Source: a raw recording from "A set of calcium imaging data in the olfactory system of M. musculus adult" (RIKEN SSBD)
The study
In vivo two-photon calcium imaging at several levels of the adult mouse olfactory system, comparing activity during nasal airflow (natural breathing, artificial sniffing or continuous flow) with activity during odors at several dilutions.

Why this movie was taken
One of many odor trials, not chosen for what it shows. The mouse is tracheotomized, with artificial sniffing (one cycle per 0.6 s, inferred). Mitral/tufted cells, probably their dendrites in glomeruli (inferred), carry GCaMP3, brighter when calcium rises. The odor, 'Hex' (hexanoic acid or hexanal) 1:100, lasts 12 s; onset at about 55 s, hence offset near 67 s, is inferred, not recorded. Both panels show the same 453 x 24 µm strip, 0.66 µm per pixel, enlarged 3x. Top: gray fluorescence. Bottom: dF/F against the mean of 48-53 s; black no change, red +30%, yellow +80%, white +150% or more, blue -25%, cyan -50%. There are 272 frames, 0.103 s apart (about six per sniff), each the mean of 3 scans, from 48.0 to 75.8 s of an 81 s recording. The 4 µm blur limits fine detail in dF/F; detector offset is not subtracted, and motion and bleaching are uncorrected. No breathing trace, printed clock or scale bar.

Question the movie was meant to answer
Does mitral/tufted calcium change around the odor exposure during artificial sniffing and, if so, where and when?

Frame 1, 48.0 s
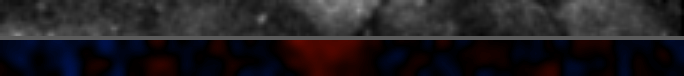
Mitral and tufted cells are the output neurons of the olfactory bulb. Each normally sends its main dendrite into one glomerulus, where it meets axons from sensory neurons that share a single odorant receptor. Those axons release glutamate when odor, or in some cases airflow pressure alone, excites them in the nose, while periglomerular and short-axon cells shape the input by inhibition. Calcium entering the active dendrites brightens GCaMP3, which follows firing with a lag of a few tenths of a second and so partly smooths single sniffs. Because the trachea is cut, air reaches the nose only with the artificial sniff, so the experiment can ask what Hex adds to any airflow-driven rhythm.

No odor is expected yet. The strip holds several broad patches of labelled neuropil, probably glomerular dendrite tufts, separated by dimmer tissue that may be unlabelled cells or vessels. The brightest patch, about 60 µm wide and so glomerulus-sized, sits slightly, about 7-10%, above its own 48-53 s average, whereas its neighbours show only weak, scattered deviations. Its mitral/tufted dendrites may therefore be weakly active before odor, either spontaneously or with a sniff; one frame cannot separate these, and tissue motion could contribute.

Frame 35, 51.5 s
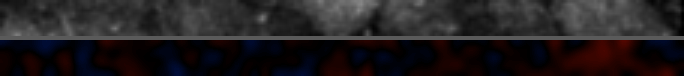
Before odor, mitral/tufted dendrites in two glomerulus-sized territories already pulse weakly with the artificial sniff. The brightest tuft rises at 48.5, 49.1, 49.7, 50.4 and 51.0 s, once every 0.6 s, cresting only 3-10% above its mean and dipping up to 8% below between sniffs. The far-end tuft pulses at the same interval, about 0.05 s earlier on average, with its largest crests near 13% at 48.5 s and 9% at 49.0 s and later ones near 5%.

The tissue between these tufts barely takes part, so the rhythm is specific to particular glomeruli, as expected if sensory neurons with some receptors respond to airflow itself. In other work about half of glomeruli respond to odor-free airflow, with strengths that depend on the glomerulus (PMC13116878). Pulse size varies from sniff to sniff, so the drive or the circuit's excitability fluctuates on top of the rhythm. Dim neighbours that stay flat argue against a sniff-linked movement of the whole tissue, though a small local movement remains possible. This is the background that any Hex response must exceed.

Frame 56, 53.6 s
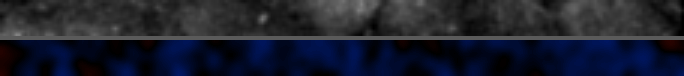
Mitral and tufted dendrites remain in their pre-odor state, with weak sniff-locked pulses and no sustained calcium rise. The brightest tuft crests at 52.1, 52.8 and 53.3 s, the last two about 8% above its mean, and dips 2-8% below it at 51.9, 52.4, 53.0 and 53.6 s. The far-end tuft keeps the same rhythm on a sinking baseline, so that from 52.3 s even its crests lie at or below the mean. The two glomeruli thus share the sniff's timing while their slower levels vary independently, as expected if each follows its own receptor input.

The dips are the intervals between sniffs, when airflow drive probably lapses and GCaMP3 releases its calcium. They are deep only in the two pulsing tufts, a few percent in the territory beside the brightest one, and nearly absent in the tissue between, so they need neither inhibition nor a movement of the whole tissue.

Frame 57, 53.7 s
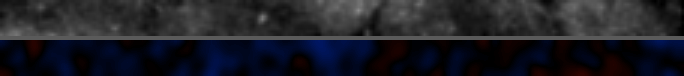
Mitral and tufted dendrites pass through the trough between two weak pre-odor sniff pulses, and odor is still not expected. The far-end tuft climbs from about 6% below its mean back to it within this tenth of a second, while the brightest tuft stays about 5% below.

This order fits the earlier pulses, in which the far-end tuft tends to crest slightly before the brightest one, so it is probably the start of the next small airflow-driven rise; GCaMP3 can begin to brighten within about 0.1 s. One step this small is still within frame-to-frame noise, and the lag of the brightest tuft is no evidence that it is inhibited.

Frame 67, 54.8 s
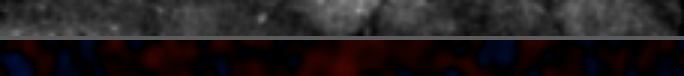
The two airflow-sensitive glomeruli complete two more weak sniff cycles, still before the inferred odor onset. The brightest mitral/tufted tuft rises from 5% below its mean at 53.7 s to 4% above it at 53.9 s, falls to 8% below at 54.3 s, and reaches 8% above at 54.6 s before easing by 54.8 s. The far-end tuft does the same with slightly smaller swings.

The tuft beside the brightest one stays within about 2% of its mean throughout, as expected if its receptor input is not airflow-sensitive. That flat neighbour also argues against a tissue movement shared across the strip as the source of the rhythm. With each cycle since 48 s falling about 0.6 s apart, these pulses most probably report sniff-timed sensory drive, although no airflow trace is available to prove it. The faint elevation at 54.8 s stays within this earlier range and is not an odor response.

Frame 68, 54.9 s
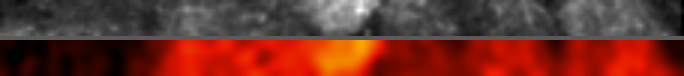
Mitral and tufted dendrites across several glomerular territories begin a large shared calcium rise, the first change clearly beyond their pre-odor variability. Within one frame the brightest tuft jumps from about 5% to roughly 50%, and up to 60% in places, above baseline. The broad neuropil on its near-end side reaches about 30% and the far-end tuft about 25%, while the tissue between gains less and the near end of the strip barely changes.

The timing fits Hex arriving with a sniff: sensory axons would release glutamate onto many tufts together, with gain differing by receptor. A stray-light offset would raise dim tissue proportionally most, yet the brightest tuft gains most.

Such a step in 0.1 s is within the indicator's reach, since GCaMP3 rises in about 60 ms in beating heart cells (PMC4630588). A small bright spot beside the main tuft keeps its brightness and merely loses contrast as the dendrites around it light up, so the change in texture does not require a shift in depth. Persistence and sniff-by-sniff repetition will test the response; onset timing alone cannot, because it is inferred.

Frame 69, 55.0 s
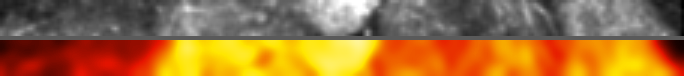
Mitral and tufted dendrites keep accumulating calcium, so the rise at 54.9 s is the start of a growing response rather than a one-frame flicker. The brightest tuft climbs to roughly 100% above baseline. The broad neuropil on its near-end side more than doubles its gain to about 75-80%, and the far-end tuft reaches about 60-70%. The tissue between gains less, and fine oblique processes there, possibly dendrites or axons, now stand out.

Similar increments in several tufts suggest that one sniff, probably now carrying Hex, drives many receptor inputs together, with the brightest tuft leading by a frame or less. The near end now joins weakly, at about 15-25%, yet its response steps up sharply at the next territory, as expected at a glomerular border. Its small bright spots brighten in place, arguing against sideways motion. Scattered light could feed this weak rise, and a depth shift remains possible.

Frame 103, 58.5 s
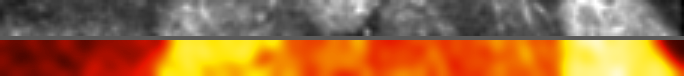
Mitral and tufted dendrites now answer each sniff of presumed Hex with a separate calcium pulse, riding on a raised level that differs by glomerulus. Crests recur about every 0.6 s. The near-end-side territory peaks at about 147% above baseline at 55.6 s and still crests at 123% at 58.1 s, with troughs falling from about 110% to 80%. The originally brightest tuft decays much faster, from crests of 124% to 78% with troughs near 40%. The far-end tuft peaks at 134% at 55.7 s and holds its crests near 120%. The tissue between weakens from about 100% to 60%, and the near end from 44% to 20%.

Pulses this regular, and up to ten times larger than before odor in territories that scarcely pulsed then, show that each inhalation renews the Hex input and that calcium partly clears before the next. After its first few sniffs the far-end tuft usually crests about 0.1 s before the near-end-side territory, while the tissue between crests slightly after it. In other work glutamate input to glomeruli also differs in latency over this range (PMC8059884). Receptor-specific sensory adaptation, or inhibition from periglomerular and short-axon cells, could explain why the brightest tuft fades first.

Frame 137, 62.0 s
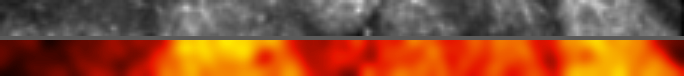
Mitral and tufted dendrites keep pulsing with every sniff while the Hex response weakens gradually, at a different pace in each glomerulus. The far-end tuft loses most: its crests fall from about 121% to 91% above baseline, and its troughs from about 75% to 52%. The near-end-side territory declines more gently, cresting at 112% and then about 97%, and overtakes the far-end tuft in average level near 59.7 s. The originally brightest tuft, having already dropped early, now eases only from crests of 67% to 56% with troughs near 30%. The tissue between first strengthens, to crests of about 75-80% at 60.6 s, and then falls back.

The decline is carried by successive smaller pulses rather than by a single stop, so the drive per sniff is probably waning. Receptor-specific sensory adaptation, or inhibition that reduces glutamate release, could give the different courses and the brief recovery in the tissue between; uniform bleaching or drift in illumination could not. The near end stays weakly raised at 10-20%, still pulsing slightly, part of which may be scattered light.

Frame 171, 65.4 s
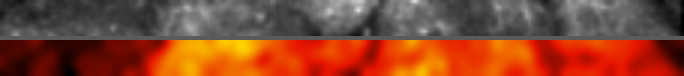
Mitral and tufted dendrites continue one calcium pulse per sniff, and the far-end tuft goes on adapting faster than its neighbours. Its crests shrink from about 86% to 68% above baseline and its troughs from about 50% to 30%, in steps of one sniff rather than in sudden losses. The near-end-side territory declines more slowly, from crests of 92% to about 80% and troughs of 65% to 48%, and keeps the highest average level. The originally brightest tuft hardly changes, at crests near 50% and troughs near 20%, and the tissue between holds its crests at 50-60%.

The far-end tuft now crests 0.1-0.2 s before the near-end-side territory, so at 64.8 s it is already falling while the others are still high. Such moments reflect a stable difference in sniff timing, not a sudden exchange of activity. The maintained pulses in the tissue between suggest that it has its own input rather than light spilling from the far-end tuft. Receptor-specific adaptation or growing local inhibition probably weakens the far-end input; calcium alone cannot separate them.

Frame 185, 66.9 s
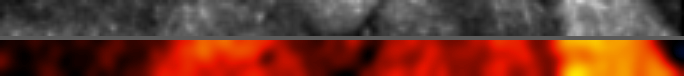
Mitral and tufted dendrites give what look like their last two full Hex pulses, then fall without the next rise in most of the strip. The near-end-side territory swings between about 46% and 79% above baseline, cresting at 65.9 and 66.5 s, with the tissue between and the originally brightest tuft moving alongside it. The far-end tuft again runs 0.2 s ahead, cresting near 60% at 65.6 and 66.3 s, with troughs near 30%.

Each inhalation probably drives the far-end input at a shorter delay, through receptor-specific sensory timing, or its pulse is cut short sooner by local inhibition. The falls within a sniff are not too fast for the sensor: GCaMP3 signals decay in about 0.2 s in beating heart cells (PMC4630588). Territories that barely pulsed before odor pulse strongly now, so a mechanical rhythm is not the main source.

By 66.9 s the near-end-side territory has reached 35% and the brightest tuft 11%, already below their preceding sniff troughs, while the far-end tuft has climbed back to about 60%. Sniff-timed Hex drive may therefore be failing everywhere but there, twelve seconds after the response began.

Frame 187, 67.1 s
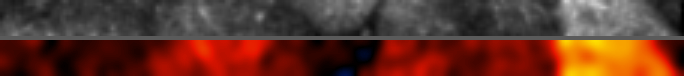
Mitral and tufted dendrites in most of the strip continue to lose calcium while the far-end tuft holds its own. Over two frames the near-end-side territory slips from about 35% to 25% above baseline, the tissue between the tufts from about 25% to 16-19%, and the originally brightest tuft from 11% to 3%. The far-end tuft stays near 60%, and up to 70% in places.

A near-end-side crest was due at about 67.1 s, one sniff after the last at 66.5 s, but none appears, and these territories now lie below every trough they reached during the response. An ordinary sniff trough is therefore unlikely, and Hex has probably stopped arriving, in line with the inferred offset near 67 s. The smooth fall, with a time constant near a quarter of a second, is about what GCaMP3 would show when its drive ends. The far-end tuft's steady level is at the height of its last crests, so it cannot yet be told whether its input persists or its calcium is merely slow to clear. Small dips below baseline in the dim gap beside the originally brightest tuft are within earlier variation and do not show inhibition.

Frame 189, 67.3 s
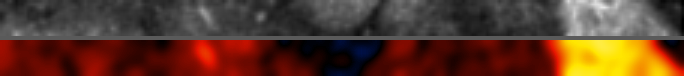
Mitral and tufted dendrites in the far-end tuft gain calcium while those across most of the strip keep losing it. The far-end tuft climbs from about 58% to 77% above baseline, higher than its late crests of about 60% while Hex was presumably still arriving, so it is newly excited and not just slow to clear. The near-end-side territory slips to about 19%, leaving one fine oblique process at roughly 38%, and parts of the originally brightest tuft now dip just below baseline.

Going by the earlier sniff rhythm, most of these territories should have recovered by now and the far-end tuft should be near a trough. Drive has therefore probably changed as Hex ends, and the far-end tuft behaves as though odor removal excites it. Falling odor could release it from inhibition, or relieve sensory neurons that a high concentration had driven into block. Its neighbours fall smoothly, which argues against a tilt of the tissue. The small below-baseline patches lie within earlier variation and do not establish inhibition.

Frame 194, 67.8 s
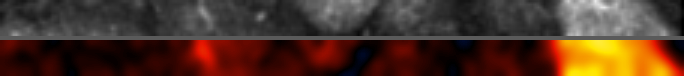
Mitral and tufted dendrites in the far-end tuft reach the peak of a rise that follows the inferred Hex offset, while most of the strip approaches its pre-odor calcium. The far-end tuft climbs to about 91% above baseline at 67.5 s, its highest level for about six seconds, dips to 66% at 67.7 s and begins to turn up again. Its late pulses had crested near 60%, so this is an off-response, not merely a lingering one. The dip suggests that sniff timing still shapes the input.

The near-end-side territory slides to about 14%, with its fine oblique process still near 35%, which fits Hex drive having ended and calcium draining.

The originally brightest tuft recovers from baseline to about 15% at 67.6-67.7 s and eases to 10%. This small pulse, after a full sniff without one, probably marks airflow drive returning once Hex drive has faded, and it is already larger than the pre-odor crests of up to 10%. So quick a recovery argues against lasting inhibition of this glomerulus.

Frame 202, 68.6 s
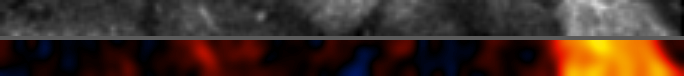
Mitral and tufted dendrites in the far-end tuft stay strongly active after the inferred Hex offset, now pulsing again at the sniff interval, while most other territories are back near pre-odor calcium. The far-end tuft regains about 82% above baseline at 68.1 s, drops to 48% at 68.3 s and recovers to 60% by 68.6 s. Each inhalation therefore still times its drive. Release from inhibition, lingering odor in the mucus or slow sensory deactivation could sustain it; in other recordings, odor offset recruits mitral/tufted activity distinct from the response during odor (PMC13066794).

The originally brightest tuft pulses to about 17% at 68.3 s, one sniff after its 67.6 s rise, then returns near baseline. It crests when the far-end tuft is near a trough because the far-end tuft leads within the sniff, as it did during Hex. This pulse exceeds the pre-odor crests, so airflow may now drive the glomerulus more effectively than before. The fine oblique process stays near 25-30%, so its calcium clears more slowly than its neighbours'.

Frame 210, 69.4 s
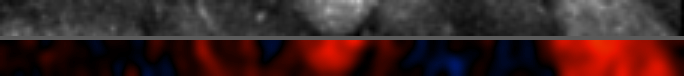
Mitral and tufted dendrites in the far-end tuft now lose much of their after-odor calcium, while the originally brightest tuft keeps pulsing at the sniff interval. The far-end tuft falls from about 60% to 26% above baseline by 69.0 s, rises to a lower crest of 40% at 69.2 s, and is back at 25% by 69.4 s. Each crest is smaller than the last, so its drive is waning sniff by sniff, as release from inhibition runs down, odor clears or sensory neurons deactivate.

The brightest tuft rises to about 21% at 68.9 s, drops to 5%, and returns to 20% at 69.4 s. With its rises at 67.6 and 68.3 s, that makes four about one sniff apart and slowly growing, at roughly twice the size of its pre-odor crests. Airflow locking is therefore clear, and the glomerulus seems more responsive to airflow than before Hex, or more so than the same airflow with residual odor alone would explain.

The fine oblique process is still raised at about 20%; weak dips beyond the brightest tuft remain small.

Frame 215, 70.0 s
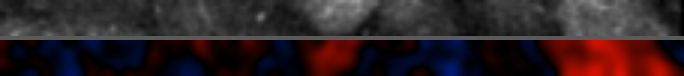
Mitral and tufted dendrites in the two active tufts keep pulsing with the sniff at different phases, while the far-end after-odor activity shrinks further. The originally brightest tuft crests at about 22% above baseline at 69.5 s, one sniff after its 68.9 s rise, drops to 4% by 69.9 s and starts up again. The far-end tuft falls to 14% at 69.6 s and crests at only 21% at 69.9 s, half its previous crest. Airflow probably still times a weakening input there.

The fine oblique process finally fades to about 10%, so its slow calcium clearance is nearly complete.

One patch between the tufts now stays about 5-7% below baseline, small but lasting longer than a sniff. After-odor suppression of firing could do this, but so could a slight depth shift or bleaching.

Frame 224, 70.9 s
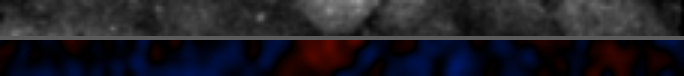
Mitral and tufted dendrites in the far-end tuft are losing the last of their after-odor activity in sniff-sized pulses. The far-end tuft falls from about 18% to 6% above baseline by 70.2 s, crests at 24% at 70.5 s, and returns to 2% by 70.9 s. That crest is still about twice its largest before odor, but its troughs have reached baseline, so little sustained drive remains between sniffs.

The originally brightest tuft crests at about 23% at 70.1 s, its largest since Hex ended and again one sniff after its last, falls to baseline at 70.5 s and crests at 17% at 70.7 s. The far-end tuft leads it by about 0.2 s, so the two are a fraction of a sniff apart rather than opposed, which receptor-specific timing explains more simply than a tilting tissue.

The patch between the tufts stays about 5-7% below baseline even when its neighbours rise. Suppression, a depth shift and bleaching remain unresolved.

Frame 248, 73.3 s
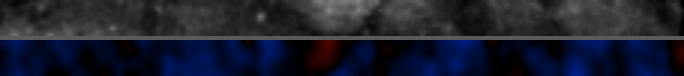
Mitral and tufted dendrites in the originally brightest tuft keep following the sniff cycle, while the far-end tuft finally loses its after-odor activity. The brightest tuft crests at 71.3, 71.9, 72.5 and 73.0 s, about 12-15% above baseline, and returns to about baseline between crests. Airflow probably drives this input on every sniff, now only slightly above its pre-odor strength.

The far-end tuft's crests shrink from about 15% at 71.1 s to 8%, 6% and 4% on successive sniffs, and it lies about 5% below baseline by 73.3 s, so its after-odor drive has probably ended.

Weak deficits spread as well: about 6% in the near-end-side territory, 7-8% in the patch between the tufts, and only 3% at the near end. Uniform bleaching would lower them all alike, whereas the deficit is greater where Hex excited more strongly, as after-odor suppression or reduced sensory release might produce. A small depth drift still cannot be excluded.

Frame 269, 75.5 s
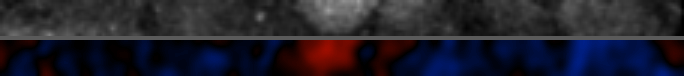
Mitral and tufted dendrites in the originally brightest tuft keep pulsing once per sniff, while the other territories stay near or slightly below baseline, so no Hex-sized response remains. The brightest tuft crests at 73.7, 74.4, 75.0 and 75.5 s, reaching 9-13% above its mean, and falls to or slightly below baseline between. This regular spacing fits airflow drive, at or just above the size of its pre-odor pulses.

The far-end tuft stays 5-9% below baseline, deepest along its near edge at about 12%, and its sniff pulses have shrunk to a few percent, although it pulsed with airflow before odor. Its afferents may be less responsive after strong odor drive, or local inhibition may persist. The near-end-side territory lies about 6% and the near end about 3% below baseline. Uneven deficits like these are not explained by uniform bleaching, though slight depth drift could contribute.

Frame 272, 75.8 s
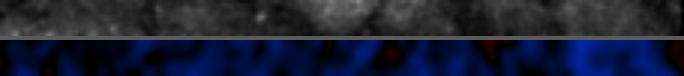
Mitral and tufted dendrites in the originally brightest tuft drop from a crest into a trough, leaving the strip with no Hex-sized calcium response as the movie ends. The tuft falls from about 13% above its mean at 75.5 s to 6%, then 1%, and dips just below baseline by 75.8 s. A fall over about half a sniff suits fading airflow drive between inhalations and matches the preceding pulses, with GCaMP3 fast enough to follow. Weak deficits of about 3-6% also cover most of the remaining neuropil, including the near-end side.

The far-end tuft stays lowest, about 10% below baseline, and its deficit now covers most of the tuft rather than mainly its near edge. Because this territory lost its response last, lasting inhibition or reduced sensory release could lower its resting calcium, but depth drift could do the same, and no later recovery is available to separate them.

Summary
Mitral and tufted dendrites collect glutamate from sensory axons in glomeruli, and GCaMP3 reports the resulting calcium. Before odor, two tufts already pulsed weakly, up to about 10-13%, once per 0.6 s sniff, while the tissue between them barely did. From 54.9 s several territories rose together and then pulsed on every sniff, with 20 crests by 66.5 s. By 55.7 s the near-end-side territory reached about 147%, the far-end tuft 134% and the originally brightest tuft 124%.

The pulses shrank at different rates: early and strongly in the brightest tuft, later and steadily in the far-end tuft, most gently in the near-end-side territory, which still crested near 80% at 66.5 s. After the first sniffs the far-end tuft crested 0.1-0.2 s before that territory. From 66.9 s most of the strip fell smoothly, with a time constant of about 0.25 s, but the far-end tuft rose from about 60% to 91% at 67.5 s, an off-response that pulsed and faded by about 73 s. The brightest tuft resumed airflow pulses at 67.6 s, at first about twice their pre-odor size. Receptor-specific drive, adaptation and local inhibition could shape these courses.

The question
Yes: calcium rises strongly around the odor exposure, and this movie shows where and when. The step at 54.9 s far exceeds the earlier sniff pulses and persists for twelve seconds in several glomerulus-sized territories; the near end responds only weakly, at most about 44%. The sniff-locked pulses grow from a few percent to tens of percent and collapse again at offset in most territories, so Hex acts mainly by enlarging a rhythm that airflow sets. By 75.8 s no rise remains, and the far-end and near-end-side territories lie about 5-10% below baseline.

The cause is answered only partly. Odor times are inferred, and there is no breathing trace or airflow-only control. However, three repeat trials in the same field show the same onset within 0.4 s, 19-20 sniff-locked crests, the far-end off-response and the later pulses of the brightest tuft. Tissue outlines move by less than about 1 µm, and territories that scarcely pulsed before odor pulse strongly during it, so motion is unlikely to be the main source; slow depth drift may still affect the small late deficits.

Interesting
1. The far-end tuft is excited as Hex ends, rising above the crests of its preceding five seconds, and outlasts the others by several seconds. Release from inhibition, recovery of sensory neurons from block by concentrated odor, or trapped odor could do this. I am confident of the event, which recurs in the repeats, but not of its mechanism. Measuring odor with a photoionization detector while imaging sensory axon terminals, then blocking local inhibition, could separate these.

2. Glomeruli crest at different times in the sniff. The far-end tuft leads by 0.1-0.2 s and the tissue between lags slightly, as known latency differences in glomerular input would predict (PMC8059884). Confidence in the timing is good, and low in whether the nose or the bulb sets it. Faster imaging of terminals with a sniff trace would test this.

3. The brightest tuft adapts most during Hex, yet afterwards pulses to airflow at first about twice as strongly as before, and more strongly still in the repeats. Recovery from adaptation, residual odor or raised excitability could explain it. Confidence is moderate; airflow-only trials before and after odor, with terminal imaging, would test this.

